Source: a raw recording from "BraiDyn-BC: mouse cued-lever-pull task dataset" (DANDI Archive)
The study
25 water-restricted, head-fixed mice were trained over 15 sessions to pull a lever with the right forelimb within 1 s of a tone and hold it for water, while the dorsal cortex was imaged.

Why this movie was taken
It is one recording of many, collected to relate cortex-wide activity to movement and learning; this excerpt was not chosen for its content. Male VGluT1-Cre::Ai162 mouse VG1-GC#116, awake, 105 days old, training day 4. GCaMP6s in excitatory neurons reports population calcium, imaged through the intact skull. Left panel: blue-excited fluorescence, fixed contrast. Right panel: blue minus violet dF/F, brighter = more active, against each pixel's 25th percentile in this clip (-4.7% black, +24.7% white); some blood-flow signal may remain on vessels. Olfactory bulbs top, visual cortex bottom, left hemisphere left. 199 frames, 0-59.4 s, each averaging 9 raw frames (about 0.3 s). No spatial scale. Tones (0.2 s): 3.9 and 16.7 s (successful pulls; water 4.5 and 17.4 s), 56.3 s (missed). Long pulls: 4.5-8.4, 17.4-22.6 s; other brief pulls and licks between. Load-sensor movement averages 2.5-3.1 times the session mean at 48-54 s.

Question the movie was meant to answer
Does activity across the dorsal cortex change around tones, pulls, licking, water and body movement, and if so where and when?

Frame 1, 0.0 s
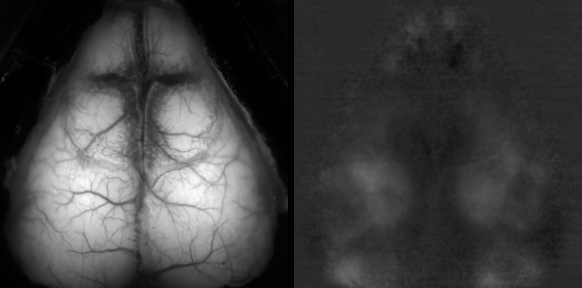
The system is the dorsal cortex of an awake mouse learning to pull a lever. GCaMP6s in its VGluT1-expressing excitatory neurons brightens when spiking and synaptic input raise intracellular calcium, so each pixel pools many cell bodies, dendrites and axons. The indicator is slow, smearing activity over hundreds of milliseconds or more. Through the skull, the fluorescence shows the olfactory bulbs, then a dark venous band that is probably the rostral rhinal veins at the front confluence of the sinuses (the transverse sinus lies at the back of the cortex; PMC10944460). Behind it lie the frontal motor areas, somatosensory cortex, midline retrosplenial cortex and posterior visual cortex; absorbing blood makes the vessels dark. These areas are linked by long-range, callosal and thalamic connections, so a tone, forelimb pull, lick or reward could engage several together. The recording probes which areas respond, and in what order.

Now, 3.9 s before the first tone, the cortex is mostly near its low baseline but not silent. Moderate calcium signal occupies paired patches in central-parietal cortex, probably limb and trunk somatosensory territory, with further patches at the posterior, probably visual, margin. Medial frontal and midline cortex stay low. The rough bilateral symmetry suggests coordinated spontaneous activity or the tail of an earlier movement; one frame cannot separate these. The small bright and dark spots over the olfactory bulbs may partly reflect residual blood-flow signal.

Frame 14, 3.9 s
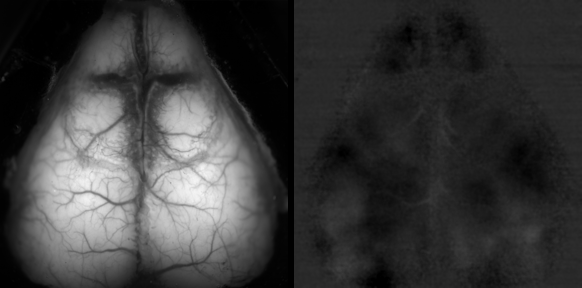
Before the tone, the cortex runs through a spontaneous, bilateral rise and fall of excitatory activity. Both olfactory bulbs brighten from 0.6 s and peak near 1 s, probably mitral and tufted cells driven by sniffing or odour, although blood flow may contribute. The parietal patches dip slightly, then strengthen with the bulbs and spread toward lateral cortex.

By 2.7 s, somatosensory and lateral frontal cortex have fallen 3-5% below their reference level on both sides, while midline and posterior, probably visual, cortex stay near reference. This matched fall suggests a shared drop in thalamic, callosal or arousal-related drive, perhaps as the animal became still. A blood-volume change is another possibility, and vessels standing out at 3.9 s show that some vascular signal remains.

The trough persists through 3.6 s and only about half lifts at 3.9 s, when the bulbs are low. The 0.3 s frame at 3.9 s includes tone onset and perhaps the first lick contact at 4.0 s, so this last step and the first vessel brightening may already belong to the trial. Everything before it cannot be a response to the tone, whose effects will be superimposed on this shifting baseline.

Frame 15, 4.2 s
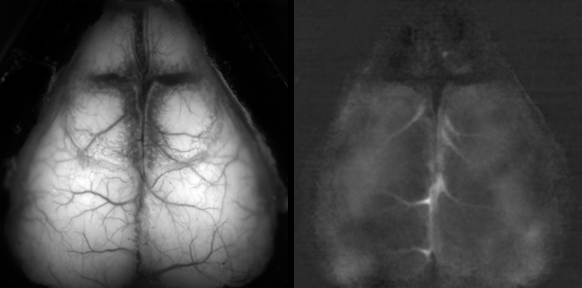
Within about 0.3 s of tone onset, excitatory neurons across both hemispheres become more active, just as licking begins (first contact 4.0 s). The signal rises in frontal motor cortex just behind the anterior venous band, in a lateral band of probable limb and face somatosensory cortex, and in posterolateral, probably visual, patches. Medial parietal cortex rises less and the bulbs stay low. The rise is too bilateral and widespread to be only a right-forelimb command, which should favour left motor cortex. It probably mixes tone-evoked arousal with licking, bracing and pull preparation, since the rewarded long pull is logged from 4.5 s; anterolateral motor cortex helps plan licking in other mice (PMC8285666). The shift could also include some rebound from the earlier trough.

The sharpest brightening follows the sagittal sinus and its tributary veins, which carry no GCaMP. The brain does not shift measurably within the image plane, and dilation would add absorbing blood, so a sudden loss of venous blood is likelier: veins draining into the sagittal sinus lose haemoglobin at the very start of locomotion in other mice (PMC11931294). Blood signal may therefore inflate the diffuse cortical rise too, especially near the midline.

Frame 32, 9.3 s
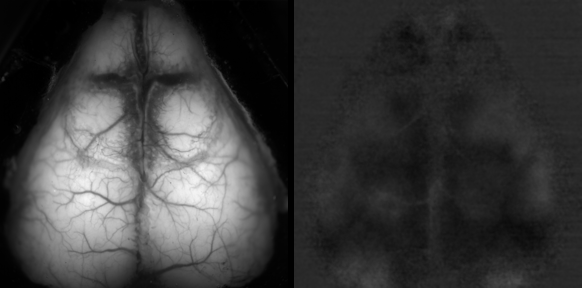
As the mouse pulls, still licking until 8.3 s, the broad rise becomes regional and briefly lateralised. At 5.1 s, 0.6 s after lever movement began, excitatory neurons in left parietal cortex, probably forelimb somatosensory, are the most active (about 12% against 8% on the right). That fits contralateral feedback from the right forelimb, although water arrived with the pull, so licking and reward are mixed in. The bulbs dip sharply, lowest at 4.8 s, and recover by 6.0 s, perhaps through altered breathing or blood flow.

From 6.0 to 8.4 s the left focus weakens while paired, more posteromedial patches, probably hindlimb and trunk cortex, stay active, the right slightly more so. Holding the lever therefore seems to involve bilateral posture as well as the arm. More lateral cortex, probably whisker territory, falls low.

By 9.3 s, after lever release at 8.4 s and the last lick at 8.3 s, the parietal patches have collapsed, while lateral cortex is only slightly above reference on either side. Loss of movement-related input probably explains the collapse, but the venous signal lasts through the hold and fades too, so blood volume probably contributes.

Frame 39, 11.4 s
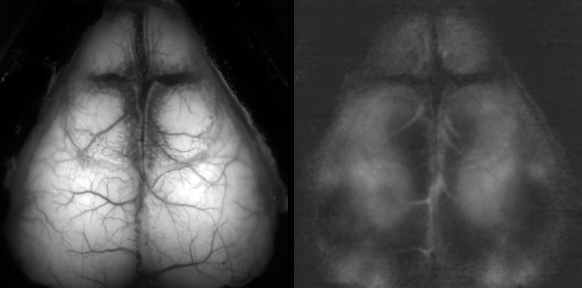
Without any tone, the cortex leaves its quiet state and re-enters a broad bilateral active one when the mouse pulls and licks on its own. Until 10.2 s most areas stay low. Lateral cortex shows a small rebound on both sides, slightly stronger on the left at 9.9 s, probably as whisker cortex responds to whisking.

From 10.5 s, excitatory neurons in lateral frontal and parietal somatosensory cortex brighten together on both sides, along with posterior, probably visual, patches. Medial frontal and medial parietal cortex lag. The lever is pulled at 10.3 s and again from 10.7 s, with lick contacts from 10.4 to 11.7 s, so movement accompanies this rise. It resembles the pattern at 4.2 s, so that rise need not have been specific to the tone. Pulling and licking overlap here and cannot be separated.

The veins are sharpest at 10.5-10.8 s and then weaken, while the parietal patches strengthen on both sides and the bulbs rise by 11.4 s. That divergence supports a real neuronal component outlasting the vascular transient.

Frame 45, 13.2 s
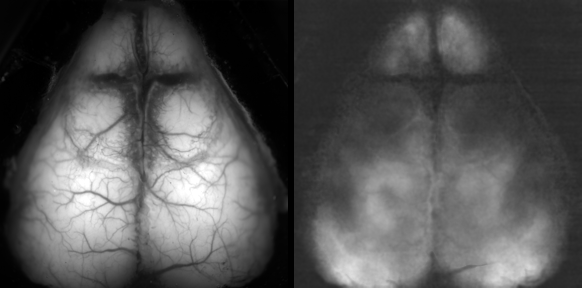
Excitatory activity shifts from the front of the cortex to the back, in two steps that follow the animal's behaviour. From 11.4 to 12.3 s, lateral frontal cortex falls from about 7% to 2% above reference on both sides as licking stops (last contact 11.7 s). The paired parietal patches persist, and the lever is still pulled until 12.7 s. This fits a licking-related frontal signal separate from limb and trunk feedback of the hold, though slow GCaMP decay blurs both. The bulbs climb throughout, probably with sniffing, unlike their dip during the first rewarded pull.

Then, from 12.6 s, around lever release, probable visual cortex brightens rapidly along its posterolateral margins and becomes the most active region by 13.2 s (about 17%). Medial parietal and retrosplenial cortex fill in and the limb and trunk patches strengthen too, so this is a shared posterior activation rather than an exchange with visual cortex. Lateral frontal and probable whisker cortex stay comparatively low. With no tone here, a postural movement after release, arousal, eye movement or spontaneous activity are possible drivers; the frames cannot separate them.

The bright venous pattern is largely gone by 12.3 s, and a posterior vein later stands dark against brightening tissue, which favours a neuronal source for this second rise.

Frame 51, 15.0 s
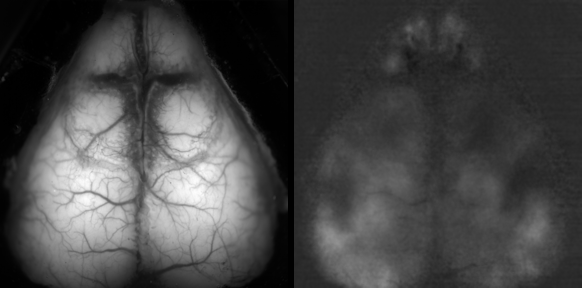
The posterior wave of excitatory activity ends, and the cortex drifts back toward a quiet state before the next tone at 16.7 s. Probable visual and medial parietal-retrosplenial cortex hold their activity until 13.5 s. The medial signal then drops by 13.8 s, leaving the paired parietal patches as separate islands that last until 14.7 s and are weak by 15.0 s. Such a graded fall over about 1.5 s fits reduced firing smoothed by slow GCaMP6s decay. Its uneven order suggests that regional inputs withdraw at different times, with presumed limb and trunk cortex losing drive late.

At 15.0 s the far lateral posterior patches, probably lateral visual areas, remain the most active, while cortex nearer the midline has faded. Probable whisker cortex stays low, notably on the right. The bulbs stay bright until 14.1 s, then fall patchily. Dark spots there and a dark parietal vein suggest that delayed blood-volume increases may contribute to the decline.

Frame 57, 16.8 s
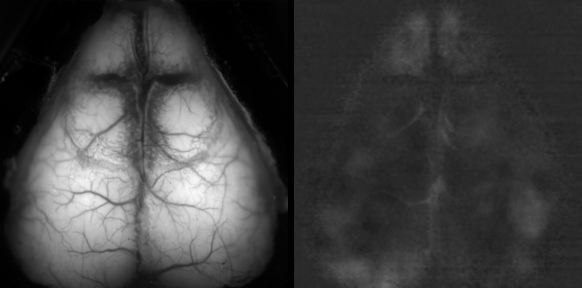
The cortex finishes quieting before the second tone, then shows only a weak first change as the tone plays. Presumed limb and trunk cortex loses its remaining excitatory activity by 15.6 s, and the lateral posterior areas fade by about 16.2 s. Probable visual cortex at the left posterior margin stays active, so the quiet state is regional. Central and lateral parietal cortex is lowest at 16.2-16.5 s, probably from withdrawn body and whisker input, perhaps with delayed blood volume.

The right posterolateral patch and left bulb begin to rise by 16.2-16.5 s, before the tone at 16.7 s, so neither rise starts as a response to it. At 16.8 s, a frame that includes most of the tone and the first lick contact at 16.9 s, both bulbs are raised, and small left lateral parietal and right frontal patches brighten faintly. The veins brighten abruptly while nearby cortex stays low. The brain does not shift measurably in the image plane, so a quick fall in venous blood volume as the animal braces or starts to lick is likelier than displacement. The long pull is still 0.6 s away, so little pull-related feedback is expected yet.

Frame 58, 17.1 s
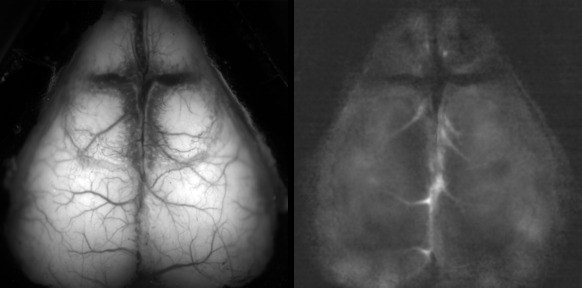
The dorsal cortex now enters the broad active state only hinted at in the previous frame. About 0.4 s after tone onset, excitatory neurons in frontal motor and lateral parietal, probably limb and face, cortex raise their calcium together on both sides, while medial parietal cortex rises slightly less and the bulbs hardly change. The pattern resembles 4.2 s, and both frames precede the logged long pull by about 0.3 s but follow the first lick contact (4.0 and 16.9 s). The repeat therefore fits tone-evoked arousal plus licking, bilateral bracing and pull preparation. A similar rise at 10.5-10.8 s, with pulling and licking but no tone, argues against tone specificity.

The sagittal sinus and its tributaries brighten most, about 15% against 5-6% in nearby frontal and forelimb cortex. The anterior venous band stays near its reference level and looks dark only against its brighter surroundings. Early blood loss from the midline veins, as at locomotion onset in other mice (PMC11931294), explains this better than displacement, which is not measurable in the image plane. Part of the diffuse rise may still not be neuronal.

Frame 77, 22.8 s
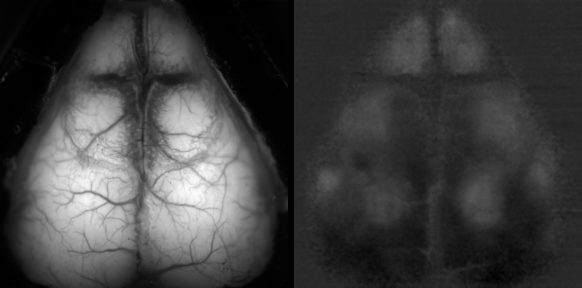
The second pull replays the first trial's sequence: broad activation, then a left somatosensory focus, then paired posteromedial patches. At 18.0 s, 0.6 s into the pull and just after water, excitatory neurons in lateral frontal and parietal cortex are active on both sides, most strongly in left, probably forelimb, cortex, while the bulbs dip sharply. The repeat strengthens the case for contralateral limb feedback, with licking and reward still mixed in. Lick contacts continue to 22.8 s, and lateral frontal cortex stays about 4% above reference almost as long.

By 19.8 s the right posteromedial patch, probably hindlimb and trunk, dominates, and posterolateral, probably whisker, cortex is low. The veins fade overall without matching this shift, supporting a neuronal source. At 20.7 s left, probably visual, cortex flashes for about 0.3-0.6 s with a weaker right partner, without a tone, perhaps an eye movement or spontaneous event.

Both parietal patches weaken before release at 22.6 s, so holding seems to need less drive as it continues, or feedback adapts. By 22.8 s small lateral patches, perhaps face or secondary somatosensory cortex, stand out bilaterally, the bulbs have recovered, and visual cortex is low. Release is too recent to judge.

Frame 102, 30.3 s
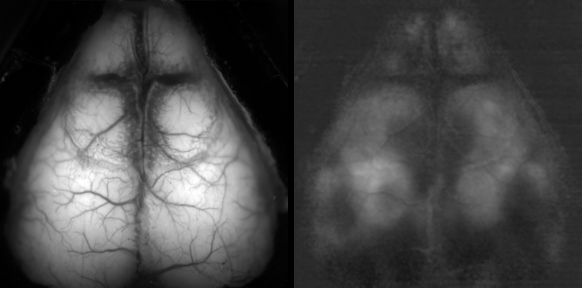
Release of the second pull repeats the first: by 24.0 s, 1.4 s after letting go, the presumed limb and trunk patches have collapsed while lateral, probably whisker, cortex rebounds on both sides. Licking has also stopped (22.8 s), so the patches could follow the hold, the licking or both.

Two active bouts then follow without a tone or water, each with self-initiated pulling and licking. During a pull at 24.7-25.6 s, excitatory neurons in parietal cortex brighten bilaterally, strongest near 25.2 s. By 26.4 s frontal and lateral cortex have fallen quiet, leaving small posteromedial patches, with the bulbs high. From 27.3 s frontal cortex rises as the veins flare, just after licking starts (27.1 s) and before the lever moves (27.7-28.5 s). Parietal cortex joins by 27.6-27.9 s, so licking or bracing probably opens the bout. The veins then fade as left, probably forelimb, cortex becomes the strongest focus from 28.5 s and stays so at 30.3 s, favouring a neuronal source.

This resembles the rewarded pulls, so neither tone nor water is needed for the left focus. It persists while the lever is idle (28.5-30.1 s), so slow GCaMP decay or other right-limb movement may sustain it until the next pull at 30.1-30.6 s.

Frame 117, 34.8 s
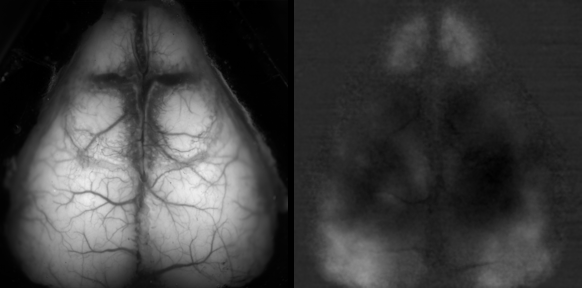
The cortex leaves its movement state, the last pull having ended at 30.6 s, and ends with excitatory activity concentrated in visual areas. At 31.2 s frontal cortex has quieted while paired limb and trunk patches persist, the left larger; by 31.8 s they have nearly collapsed. This order matches earlier bouts and suggests that body feedback outlasts motor drive, then stops abruptly.

Lateral, probably whisker, cortex rebounds bilaterally at 32.4 s. By 32.7-33.0 s, with a few lick contacts (32.6-32.8 s), activity sharpens into posterolateral foci, and medial frontal cortex and the veins brighten briefly. At 33.9-34.2 s, just after a brief pull at 33.8 s, a band extends medially from the foci along the probable front edge of visual cortex, perhaps higher visual areas, as the bulbs peak. Visual cortex itself then brightens on both sides by 34.8 s, while somatosensory cortex drops below reference, most deeply on the right.

This differs from 13.2 s, when limb, trunk and retrosplenial cortex rose together with visual cortex. Here visual and somatosensory cortex move in opposite directions, perhaps with eye movement or stillness. Veins darken from 34.2 s, so blood volume may deepen the somatosensory trough, but it explains the visual rise poorly.

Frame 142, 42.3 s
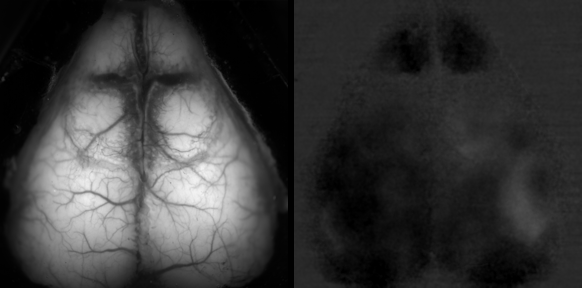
Probable visual cortex fires in repeated brief bursts while somatosensory cortex stays in a deep trough, with no tone or water. The visual activity peaks at 35.1 s, is gone by 35.7 s, flickers on the right at 36.0 s, and returns on both sides at 37.5-37.8 s. The largest burst starts on the right at 38.7 s, peaks at 39.0 s on both sides (above 24% in right visual cortex, about 13% in the left) and is over by 39.9 s. It is the strongest regional signal so far. Medial parietal strips beside the midline brighten with the bursts, while somatosensory cortex lies about 3-5% below reference. Bursts this brief and focal fit synchronous visual-retrosplenial input, perhaps from eye movements or spontaneous activity.

Between bursts, at 38.1 s, lateral frontal cortex brightens bilaterally as the mouse pulls (37.9 s) and licks (37.9-38.2 s). In other mice anterolateral motor cortex serves lick planning (PMC8285666), so a licking-related signal is probable.

During a pull at 40.7-41.3 s without licking, medial frontal cortex brightens first, then parietal cortex, with paired posterolateral foci; lateral frontal cortex hardly rises. By 42.3 s only a right lateral band stands out, probably whisker cortex. The bulbs, high until 37.2 s, end very low, possibly through altered breathing or blood flow.

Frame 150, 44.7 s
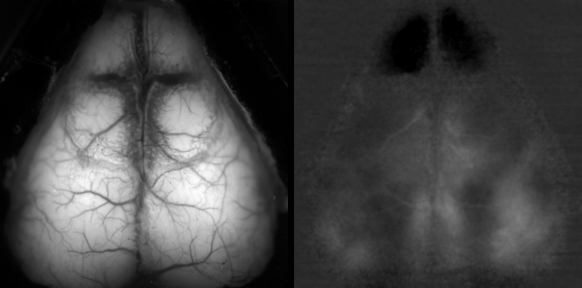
The cortex first completes its lateral rebound, then recruits a midline network without a tone or water. The left, probably whisker, cortex joins the right by 42.6-42.9 s, so the asymmetry at 42.3 s was mostly a brief lag between hemispheres rather than one-sided input. By 43.2 s, just after a brief pull at 43.0 s, activity concentrates in matched posterolateral foci with a weaker parietal rise, while visual cortex stays low, especially on the right; all of this fades by 43.8 s.

From 44.1-44.4 s, excitatory neurons in paired strips beside the midline, probably retrosplenial cortex, become active while parietal cortex is still low. By 44.7 s, as the lever is briefly pulled again, medial frontal cortex and a broad right posterolateral area have brightened too. Lateral frontal cortex stays near reference, and no licks are logged. Retrosplenial and medial frontal areas are reciprocally connected in mice, so shared drive from arousal, orienting or movement preparation is plausible. The veins flare only at 44.7 s, after the strips appear, favouring a neuronal onset with a later movement-linked vascular contribution.

The bulbs partly recover by 43.5 s, then drop deeply, unlike their high state before the visual rise at 34.8 s, so this is probably a different state.

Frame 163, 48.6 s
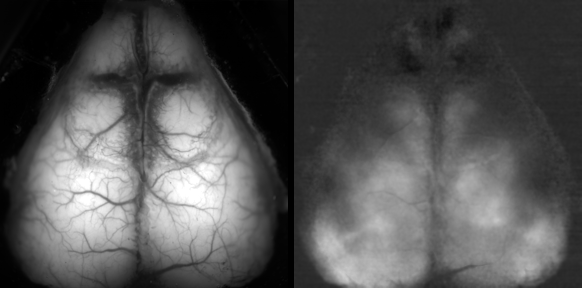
The cortex switches from brief regional bouts into the strongest broad activation so far, as the load sensor records its most vigorous body movement (48-54 s), without a tone, water or licking. The midline strips give way by 45.3 s to parietal activity, focal in left, probably forelimb, cortex and more lateral on the right, and nearly everything is quiet by 45.9 s. At 46.5-46.8 s medial frontal patches and posterolateral crescents, perhaps whisker cortex and its neighbours, are active together on both sides. They fade into a deep parietal trough at 47.4 s.

Excitatory neurons then rise diffusely by 48.0 s, in the same frame as a lever pull (48.0-48.8 s). By 48.6 s presumed limb and trunk cortex, visual cortex and medial frontal cortex are strongly active on both sides, while lateral frontal cortex stays low, consistent with the absence of licking. Body feedback plus arousal is probable; in other mouse studies movement also excites visual cortex. Somatosensory and visual areas rise together, as at 13.2 s, unlike the opposed pattern of 34.8-39.0 s. Veins stay dark against bright tissue, favouring a neuronal source. The frames cannot tell whether cortex or movement led.

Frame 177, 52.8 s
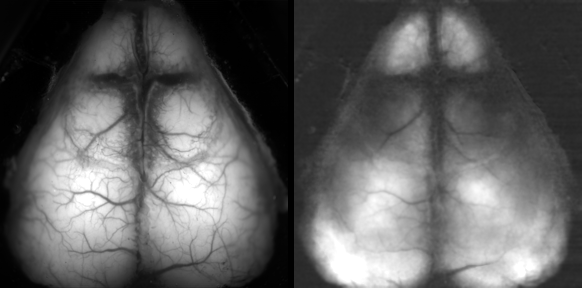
The cortex holds its broad active state for over 4 s while vigorous body movement continues. This far outlasts a single GCaMP6s decay, so excitatory neurons must keep being driven. Visual and medial parietal-retrosplenial cortex stay strongly active, with the posterolateral visual margin strongest, especially on the left by 52.2 s. In other mice, running and arousal depolarise visual cortex but hyperpolarise barrel cortex (PMC5883328), which fits the strong visual signal beside a dimmer lateral, probably whisker, region here.

The bulbs switch from low to strongly active between 49.2 and 50.1 s, after the cortical rise, and stay high apart from a slight dip at 50.7 s. Sustained sniffing is likely. Unlike during the two rewarded pulls, movement here accompanies high bulb activity, so bulb dips are not a general movement effect.

Lateral frontal cortex instead sinks to about its reference level on both sides at 50.1-51.3 s. The lever is touched several times but no lick is logged, so this fits a region driven more by licking than by body movement, and it argues against a uniform artefact. By 52.8 s it and the lateral, probably whisker, cortex partly recover. Frontal veins darken then, suggesting a vascular contribution.

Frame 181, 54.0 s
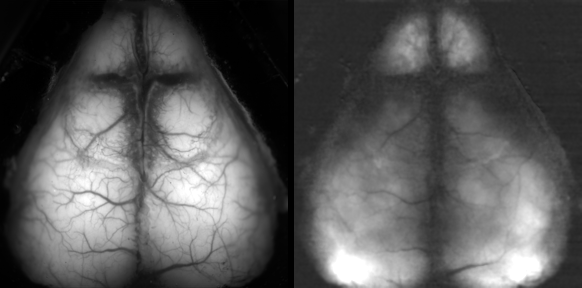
The broad active state breaks up as the period of vigorous body movement nears its end and licking resumes (53.4 s), and excitatory activity moves from medial to lateral cortex. The presumed limb and trunk patches, together with medial parietal and retrosplenial cortex, fade steadily from 53.1 s. The left patch goes first, while the right remains a distinct island until 53.7 s and is weak by 54.0 s. Meanwhile lateral parietal, probably whisker, cortex brightens, most strongly on the right (about 18% against 12% on the left).

The direction resembles the lateral rebound after both lever holds, but here it is several times larger and accompanies licking. It probably marks waning body feedback with renewed whisking or other face movement. The fade starts before 54 s, but the load-sensor average cannot show exactly when movement slowed. Opposite changes in neighbouring areas argue against one global blood-volume effect, although midline darkening could include some.

The posterolateral visual foci stay strongly active on both sides, so visual or arousal-related drive outlasts body-related drive. The bulbs remain high but dim slightly, with vessels standing out darker, so blood flow may contribute.

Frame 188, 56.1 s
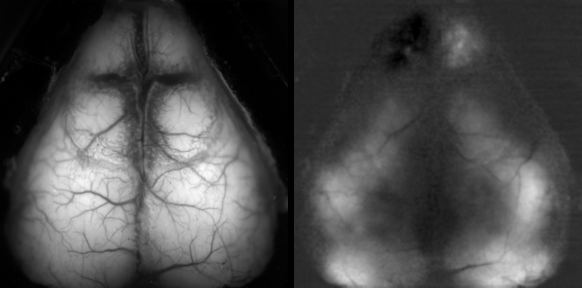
The cortex completes its exit from the movement state, leaving a lateral ring of activity around a quiet midline just before the missed tone at 56.3 s. Excitatory neurons in medial parietal, probable limb and trunk, and retrosplenial cortex lose calcium steadily. The midline reaches reference by 56.1 s and the limb and trunk patches fall to about 2-3% above it, as expected if body feedback and arousal subside. Lateral, probably whisker, cortex stays active for the whole 2 s, the right more strongly, so it needs continuing drive, probably whisking or face movement; licks are logged until 54.8 s and again from 56.1 s. A moderate frontal strip also persists. The brightest visual foci shrink unevenly, the left by 54.6 s and the right by 55.2 s, but both visual areas remain over 10% above reference, the right higher and briefly brighter again at 55.8 s.

The bulbs dim together until 55.5 s, then the left plunges to reference and below at 55.8-56.1 s while the right partly rebrightens. Each bulb receives input from its own nostril, so unequal airflow is possible, but the left's patchy darkness also fits a local blood-volume change. Because this precedes the tone, the tone did not cause it.

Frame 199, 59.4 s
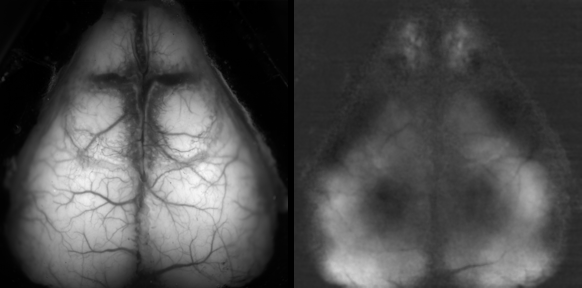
The missed tone fails to recruit the broad frontal-parietal state, although the mouse is already licking (56.1-58.8 s). At 56.7 s, 0.4 s after onset and comparable with 17.1 s, presumed limb and trunk cortex stays quiet, the frontal strip does not surge and the veins do not flare. The earlier rises therefore probably depended more on engagement, bracing and pulling than on hearing the tone, or on licking alone, although this is one trial, soon after vigorous movement.

Instead, the lateral ring that preceded the tone continues. Probable whisker cortex is strongest on the right at 57.3-57.6 s, then weakens, consistent with waning whisking. The left bulb recovers to nearly match the right by 57.6 s, and both later dim; such rapid reversal favours a transient airflow or local blood change.

By 58.5-58.8 s, as licking ends, the anterolateral frontal margins fall to or slightly below reference. At 59.4 s visual cortex, especially left, and the midline, probably retrosplenial, rise modestly, leaving the paired limb and trunk territories as quiet islands. This partly resembles the visual shift at 34.8 s, but lateral cortex remains well above reference here and the clip ends before the shift can develop.

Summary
Dorsal cortex moved between quiet states and several bilateral patterns of excitatory activity, probably shaped by callosal, thalamic and arousal-related inputs. Rises and falls before the first tone were spontaneous. In both rewarded trials, frontal and lateral parietal cortex brightened together as licking began (4.2, 17.1 s). A left, probably forelimb, focus came next (5.1, 18.0 s), then paired limb and trunk patches during the hold. These collapsed after release, followed by a weak bilateral rebound of lateral, probably whisker, cortex (9.9, 24.0 s). Self-initiated pulling and licking gave similar bouts near 10.8 and 25-31 s.

Visual cortex took part in two patterns. It rose with limb, trunk and retrosplenial cortex at 13.2 s and, for over 4 s, during vigorous movement (from 48.6 s). It fired alone in brief bursts over a somatosensory trough at 34.8-35.1, 37.5-37.8 and 39.0 s, the last exceeding 24% on the right. After 53 s medial areas faded while lateral and visual cortex persisted. The missed tone brought no frontal-parietal surge.

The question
Largely answered for movement, not for causes. Activity changes around pulls: bilateral frontal-parietal cortex at 4.2 and 17.1 s, left somatosensory cortex at 5.1 and 18.0 s, paired patches through the holds, and collapse afterward (9.3, 24.0 s). Lateral frontal cortex follows lick contacts best (r about 0.7): it fades when licking stops at 11.7 s, returns at 38.1 s, and stays near reference during lick-free vigorous movement (50-51 s). Licking overlaps most pulls, though, and at 56.1 s it brings no new frontal rise. Body movement accompanies the broadest activation (48.6-52.8 s). The tone alone has no clear effect: the missed trial lacks the surge (56.7 s), and the rise occurs uncued at 10.5 s. In another mouse a missed tone was followed by no rise until licking and pulling began; in a third, licking without a pull was enough. Water follows pull onset closely, so reward cannot be separated. With three tones, slow calcium signals, 0.3 s averaging and early venous changes, neither causes nor fine order can be settled.

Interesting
1. Limb and trunk patches give way to lateral cortex weakly after both holds and strongly near 53-54 s, when licking resumes. Body feedback may yield to whisking or face movement, or one territory may suppress the other. The sequence is fairly certain, the cause is not. Whisker and body video, sensory mapping and whisker-pad block could test this.

2. Visual cortex activates in two contexts: with somatosensory cortex around movement (13.2, 48.6 s), and in short bursts while somatosensory cortex is low (35.1, 37.8, 39.0 s). Maps within each group resemble each other (r 0.8-0.9) more than maps across groups (0.4-0.7). These could be separate arousal and eye-movement states. I am confident that the patterns differ, less about why. Pupil and eye tracking, and recording in darkness, could test this.

3. The olfactory bulbs dip during both rewarded pulls (4.8, 17.7 s) but rise during an uncued pull (11-12 s) and vigorous movement (from 50.1 s). Two later sessions of this mouse show no such deep dip at pulls. Breathing may sometimes be interrupted, but confidence is low, because blood signal is strong there. Nasal airflow recording, the separate violet channel and a GCaMP-free control could test it.

